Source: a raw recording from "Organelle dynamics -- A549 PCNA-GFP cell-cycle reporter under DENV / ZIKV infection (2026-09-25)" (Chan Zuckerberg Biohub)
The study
Live A549 human lung adenocarcinoma cells, endogenously tagged with PCNA-GFP, were left uninfected or infected with Dengue or Zika virus at MOI 5 (70,000 cells seeded per well) and imaged in 3D on the mantis correlative label-free and light-sheet microscope. The collection covers organelle and cell-cycle dynamics under infection, with 33 fields per condition for this marker.

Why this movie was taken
It is one uninfected control field, from well C2, for comparison with the Dengue (C3) and Zika (C4) wells. It was not chosen for what it shows. Left: PCNA-GFP fluorescence (white), a reporter of S-phase DNA replication foci. Right: label-free phase of the same field, one plane. There are 91 frames, 30 min apart, from 3 h to 48 h after the other wells were infected; 0.227 µm per pixel. The fluorescence is a projection that may not span the whole cell depth, reduced in size and shown at gamma 0.55 with fixed contrast; the brightest parts can saturate. Bleaching, drift and focus are uncorrected. Fields of one well can overlap. No channel reports infection, and the virtual stains are not shown.

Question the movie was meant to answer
How do the PCNA signal and the appearance of uninfected cells behave over these 45 h, as a baseline for the infected wells?

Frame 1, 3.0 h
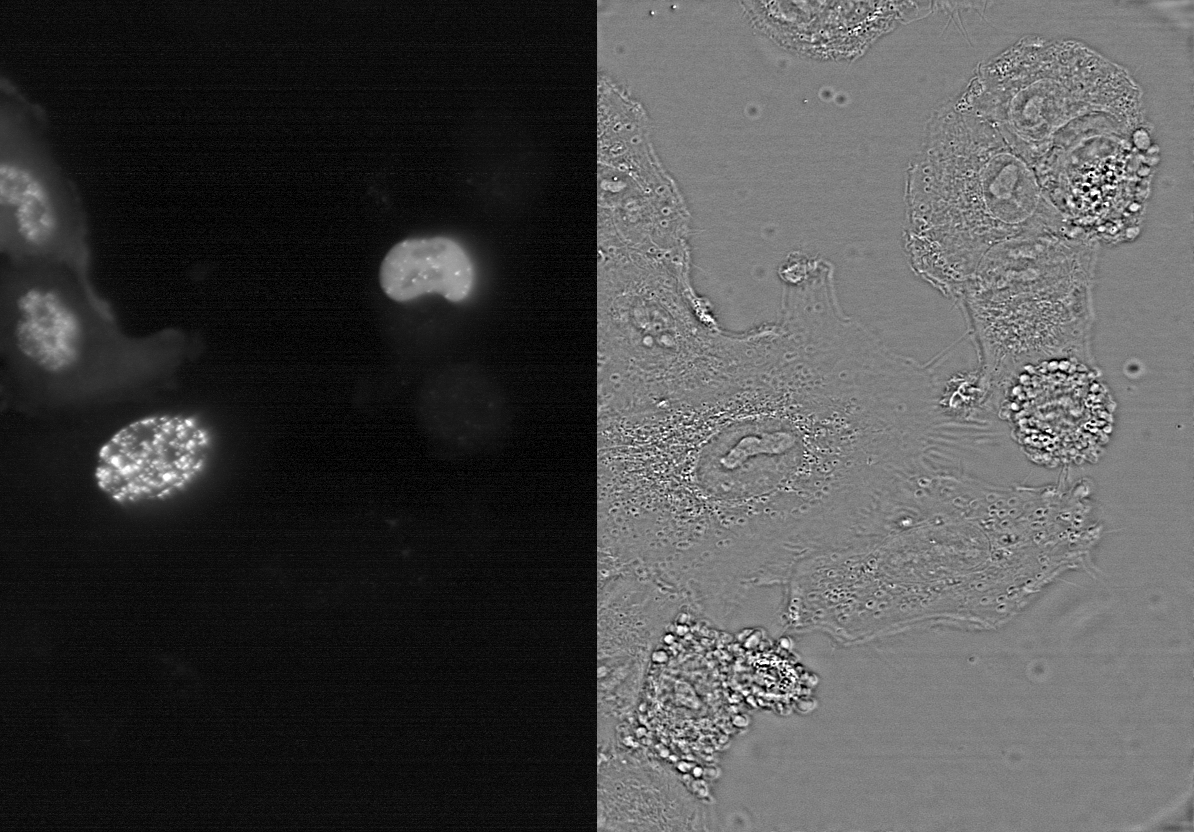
PCNA is the ring-shaped sliding clamp that holds DNA polymerases on their template. In other cycling cells it is diffuse in G1 and G2, gathers into many fine foci in early S, moves to the nuclear and nucleolar edges in mid S and forms fewer, larger foci in late S, then spreads through the cell when the nuclear envelope breaks down at mitosis. These uninfected A549 cells set the baseline for that cycle, and for ordinary growth, movement and death, against which Dengue or Zika effects can be judged.

The cells are already out of step with each other. The large, flat cell with a long, lobed nucleolus is replicating DNA: its nucleus is packed with coarse PCNA clusters, some along the rim, suggesting mid-to-late S. Two neighbours at the edge of the group have a finer, meshlike pattern, probably also S phase, with weak cytoplasmic PCNA. An indented nucleus in the separate cluster holds mostly diffuse PCNA with a few spots, so it may be entering or leaving S.

Several well-spread cells show almost no PCNA-GFP, perhaps because tagging or expression varies. Rounded, heavily blebbed cells suggest stress or death even without virus; the one below the cluster has only faint signal, and mitotic rounding cannot be excluded there.

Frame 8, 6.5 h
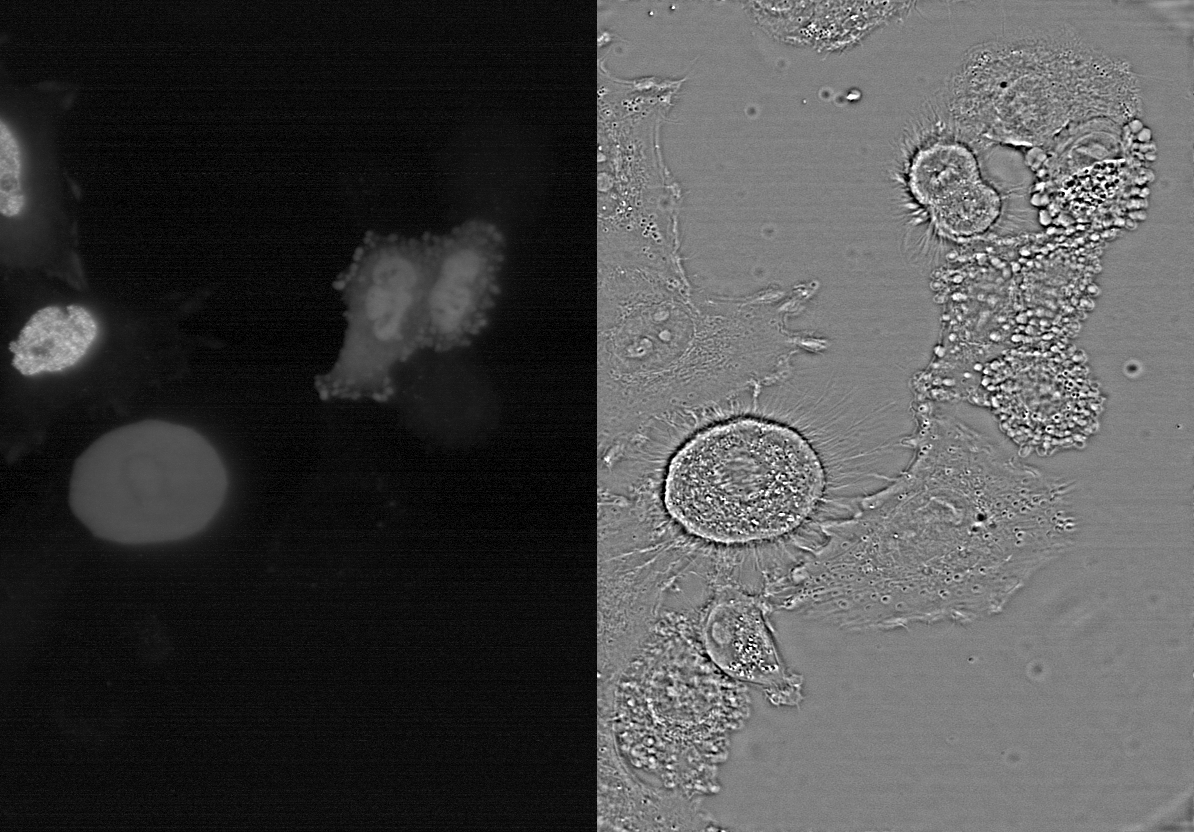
Three cells have reached division, so this field is actively cycling. The large flat cell finished replicating: its coarse PCNA clusters dropped to a few spots by 3.5 h, and PCNA then stayed diffuse, excluded from the nucleolus, until 6.0 h, as expected in G2. By 6.5 h the cell has rounded up on retraction fibres and PCNA fills it, so its nuclear envelope has broken down. The faint central outline is probably condensed chromosomes excluding PCNA.

The indented nucleus was leaving S, since it lost its spots by 3.5 h. PCNA already filled that cell at 4.5 h, so its G2 lasted only about 1 h against 2.5 to 3 h in the flat cell. It had divided by 5.0 h, and its blebbing daughters respread while PCNA re-entered their nuclei. Blebbing alone therefore does not indicate death, which weakens my earlier reading, though the round cell below has blebbed throughout, too long for ordinary mitosis. A neighbour with almost no PCNA-GFP is now pinching in two.

The two edge cells remain in S, with finely textured, brighter nuclei and less cytoplasmic PCNA, perhaps through nuclear import or new synthesis.

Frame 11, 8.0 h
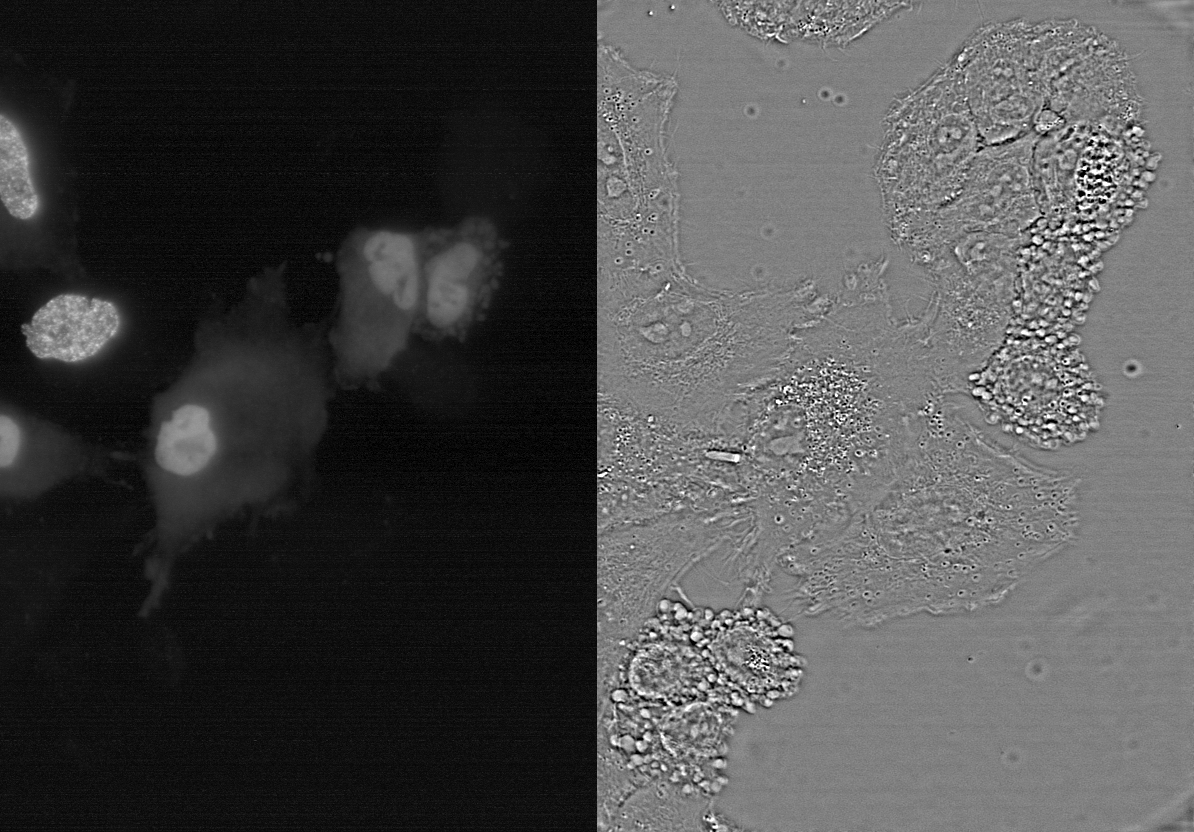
Division completes quickly here. The large cell went from PCNA-filled mitosis to two daughters between 6.5 and 7.0 h, and their nuclei already held more PCNA than the cytoplasm, so the envelopes had re-formed and import had resumed. By 8.0 h the daughters have flattened, and the one still wholly in view has a larger, smooth, focus-free nucleus, fitting early G1. Its cytoplasm dims, probably through both import and thinning.

The pinching neighbour's daughters had spread by 7.0 h. Two more cells with little PCNA-GFP rounded up at 7.0 h and had divided by 7.5 h, so weak signal does not mean a cell has stopped cycling. One was the blebbed cell at the lower edge, so my suggestion of stress or death was wrong for it. Its daughters now bleb too.

Of the earlier daughters, one has largely stopped blebbing while its sister continues. The two edge cells stay in S, their PCNA now resolving into more distinct small foci.

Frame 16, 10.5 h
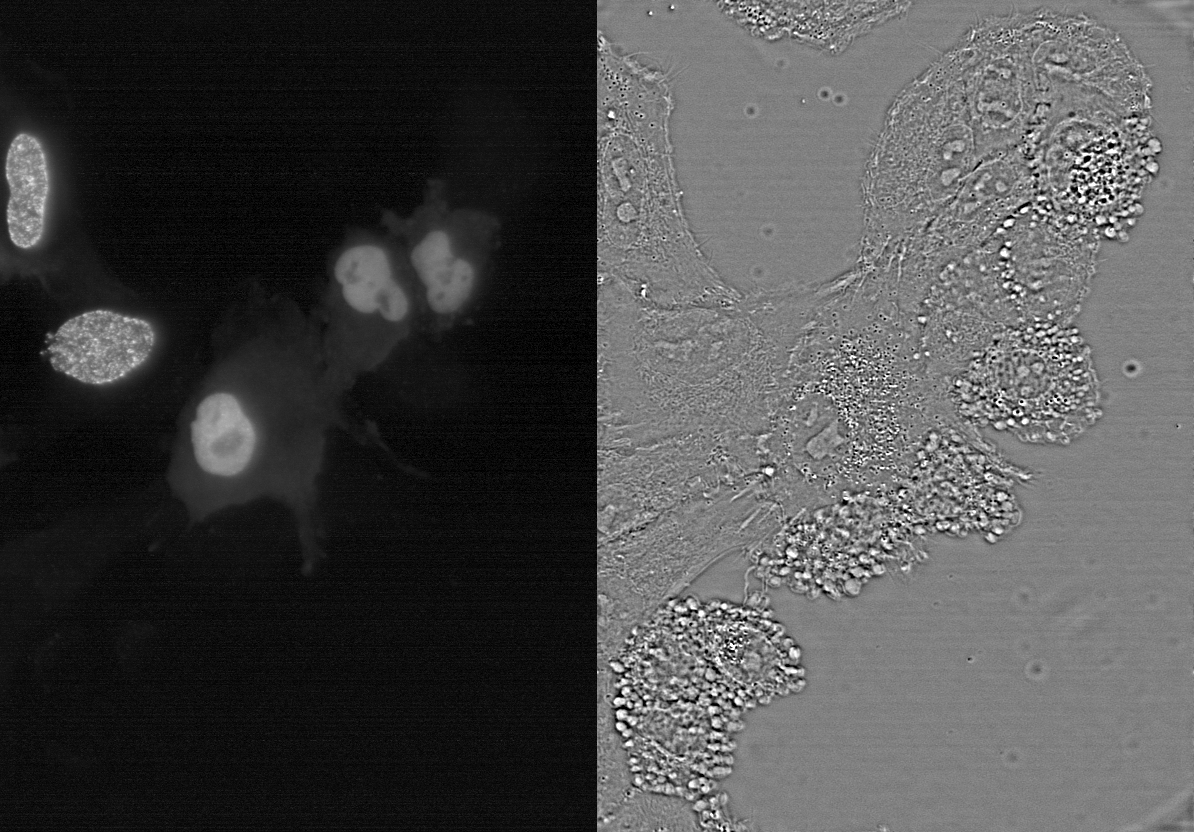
Replication in the two edge cells is advancing, probably from early into mid S. Their PCNA foci have sharpened, and by 10.0-10.5 h more of them line the nuclear rim, where late-replicating chromatin sits in other cells. Both nuclei have now held replication patterns for at least 7.5 h. One also carries small PCNA-containing protrusions at one end, perhaps nuclear blebs or micronuclei.

The newborn daughter still in view remains in G1: its nucleus grows but stays smooth and focus-free, with PCNA excluded from the nucleolus, while the cell extends and retracts protrusions.

Another flat cell with little PCNA-GFP rounded up on retraction fibres between 9.0 and 9.5 h and had divided by 10.0 h. Its daughters respread while blebbing heavily. The earlier blebbing sister has now largely flattened, so blebbing here can last about 5 h after division and still resolve. The round cell below continues to bleb without breaking up, making imminent death less likely.

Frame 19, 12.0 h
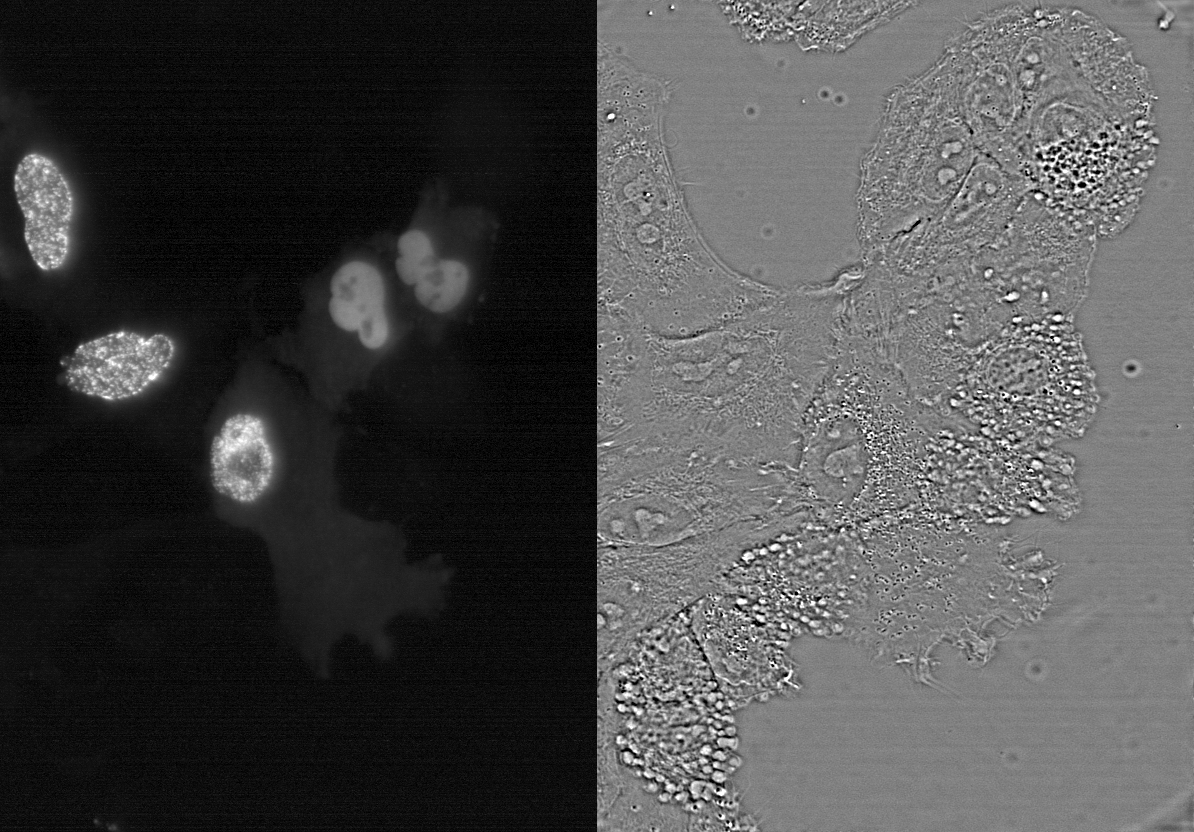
The newborn daughter has begun replicating DNA. Its nucleus was still smooth at 10.5 h, but by 11.0 h PCNA had gathered into many small foci throughout the nucleoplasm, sparing the nucleolus, and the pattern persists at 12.0 h. This abrupt change fits many origins firing as clamps are loaded onto DNA. Born between 6.5 and 7.0 h, the cell spent only about 4 h in G1; in other cultured cells, such short G1 phases occur when CDK2 activity stays high after mitosis. Meanwhile it spreads a broad, ruffled lamella into open space, so S-phase entry does not interrupt movement.

The two older daughters, already divided by 5.0 h, still hold diffuse PCNA in lobed nuclei, so G1 length varies among these uninfected cells.

The edge cells' foci grow coarser and brighter, especially along the rim, probably moving through mid S after at least 9 h of replication. Post-mitotic blebs on the newest daughters are receding as they spread.

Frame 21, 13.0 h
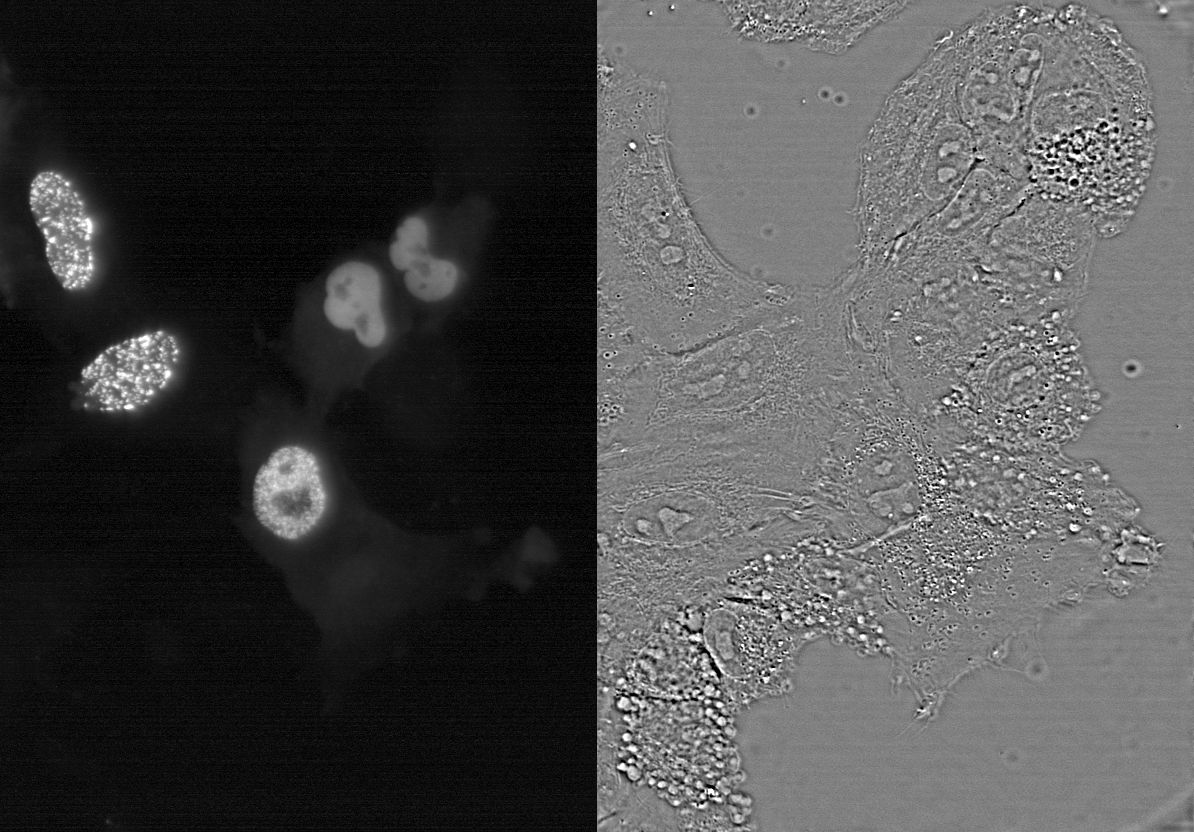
The two edge cells are moving from mid toward late S phase. Their PCNA has collected into fewer, larger clusters with darker nucleoplasm between them, many at the rim, as expected when early domains finish and clustered late-replicating chromatin takes over. They have now shown replication patterns for 10 h. The small protrusions on one nucleus persist but stay dim and lack clear foci, so they are probably not replicating much DNA.

The newborn daughter remains in early S, with many fine PCNA foci around dark nucleoli. Its nucleus has enlarged and moved toward its spreading front, probably carried by cytoskeletal forces as the cell migrates. The broad front has partly narrowed into a long arm with a ruffled tip, brighter in PCNA probably because the cytoplasm is thicker there.

The older daughters still hold diffuse PCNA at least 8 h after division, consistent with a longer G1. Blebs keep receding on cells in the main cluster, while those at the lower edge still bleb heavily.

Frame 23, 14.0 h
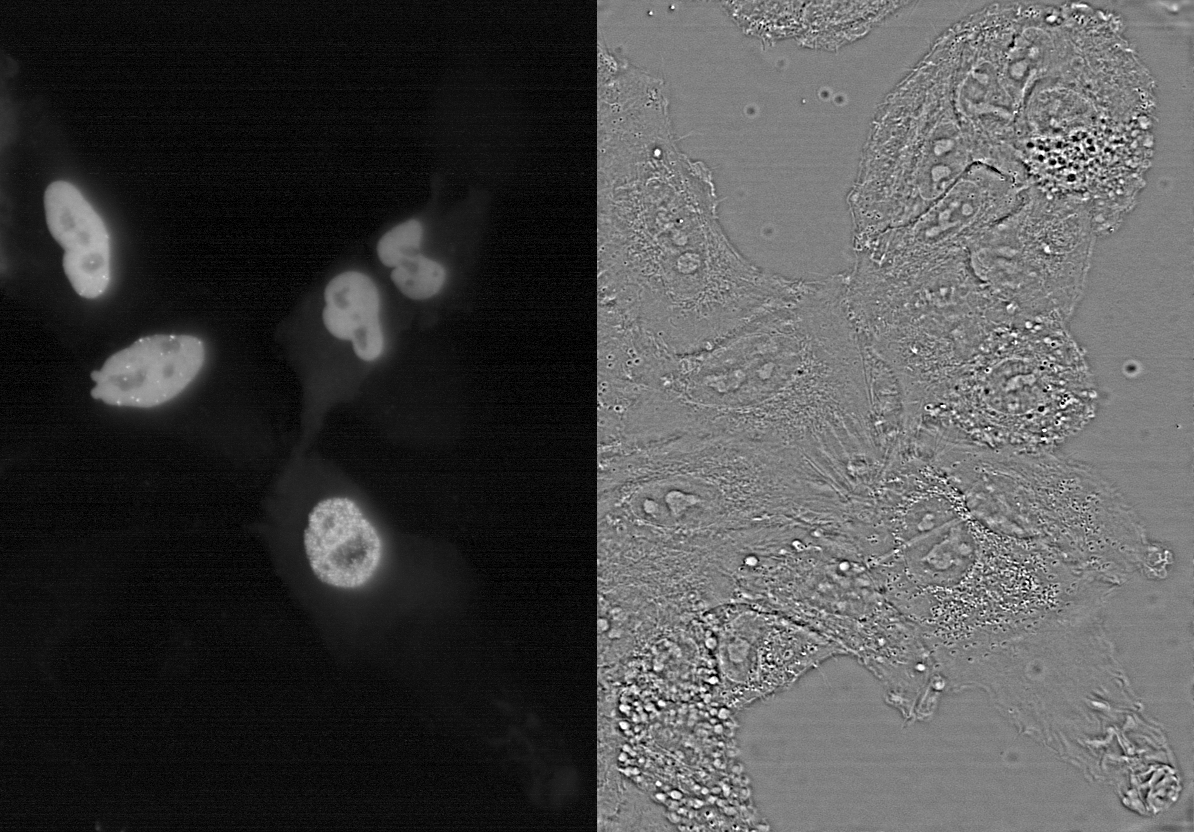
Both edge cells have essentially finished replicating their DNA and are entering G2. By 13.5 h PCNA had condensed into fewer, larger clusters over a smooth background, the late-S pattern. By 14.0 h it was diffuse and excluded from nucleoli, with only a few tiny spots left, more in one nucleus than the other. Exit is far faster than the buildup: S phase lasted at least 10.5 h, yet the clusters vanished within 30 min, as expected when the last forks terminate and clamps are unloaded (by ATAD5 in other human cells). Their near-synchrony suggests they may be sisters.

One nucleus's protrusions now nearly match its nucleoplasm in brightness, so released PCNA probably diffuses into them. That favours nuclear blebs over separate micronuclei.

The newborn daughter keeps its fine early-S foci while its front extends into a long, ruffled arm and its nucleus follows. The older daughters remain diffuse, at least 9 h after division. More cells in the main cluster have lost their blebs and flattened.

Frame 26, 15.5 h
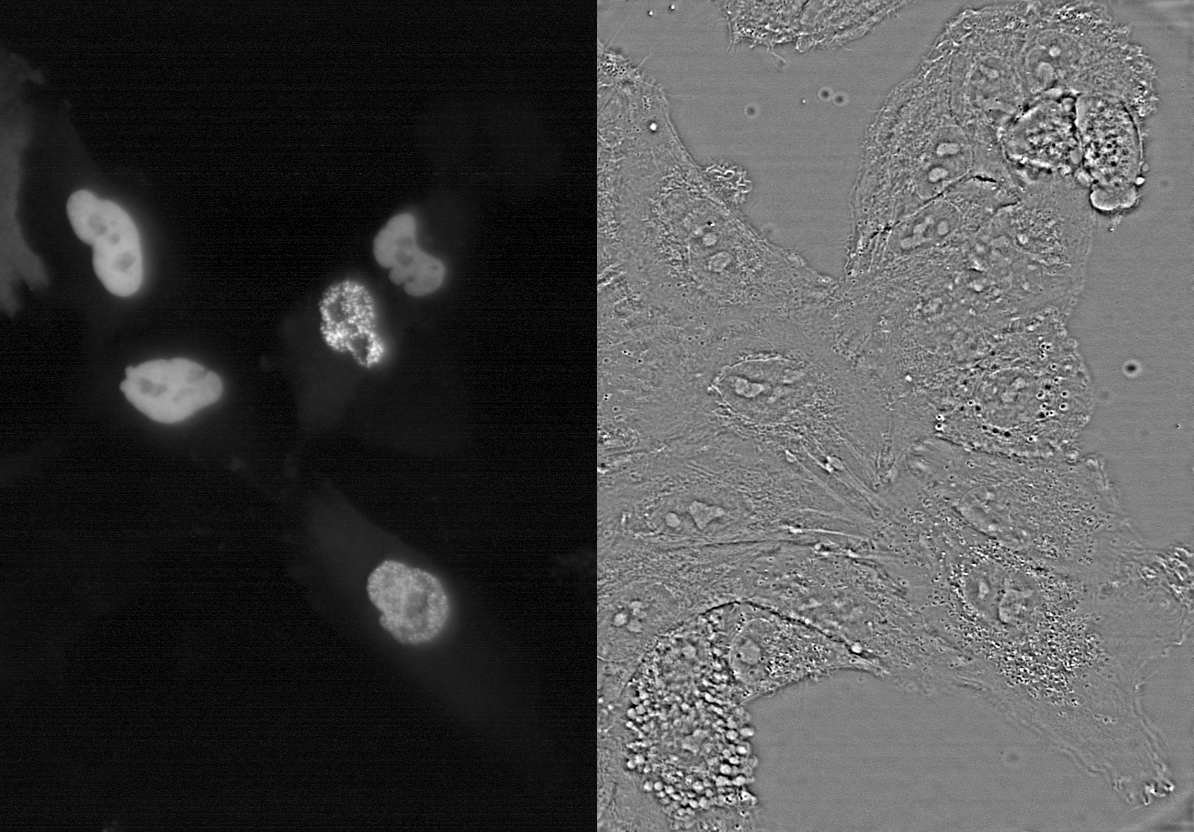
One of the two older daughters has abruptly entered S phase. Its lobed nucleus held only diffuse PCNA through 15.0 h, then by 15.5 h was packed with bright foci against a darkened nucleoplasm, as expected when many origins fire and draw the free clamp onto DNA. It therefore spent at least 10 h in G1, against about 4 h for the newborn daughter. Its sister is still diffuse, but one frame cannot show how far apart they are; in other human cells sister G1 lengths and p21 levels are positively correlated (PMC5364389).

The edge cells lost their last spots by 14.5 h and are now in G2. The protrusions on one nucleus have partly receded, which further supports blebs continuous with that nucleus.

A granule-rich cell with little PCNA-GFP at the far end of the main cluster rounded up by 15.0 h and became two blebbing daughters by 15.5 h. The newborn daughter keeps its S-phase foci while its nucleus follows its front and its rear narrows.

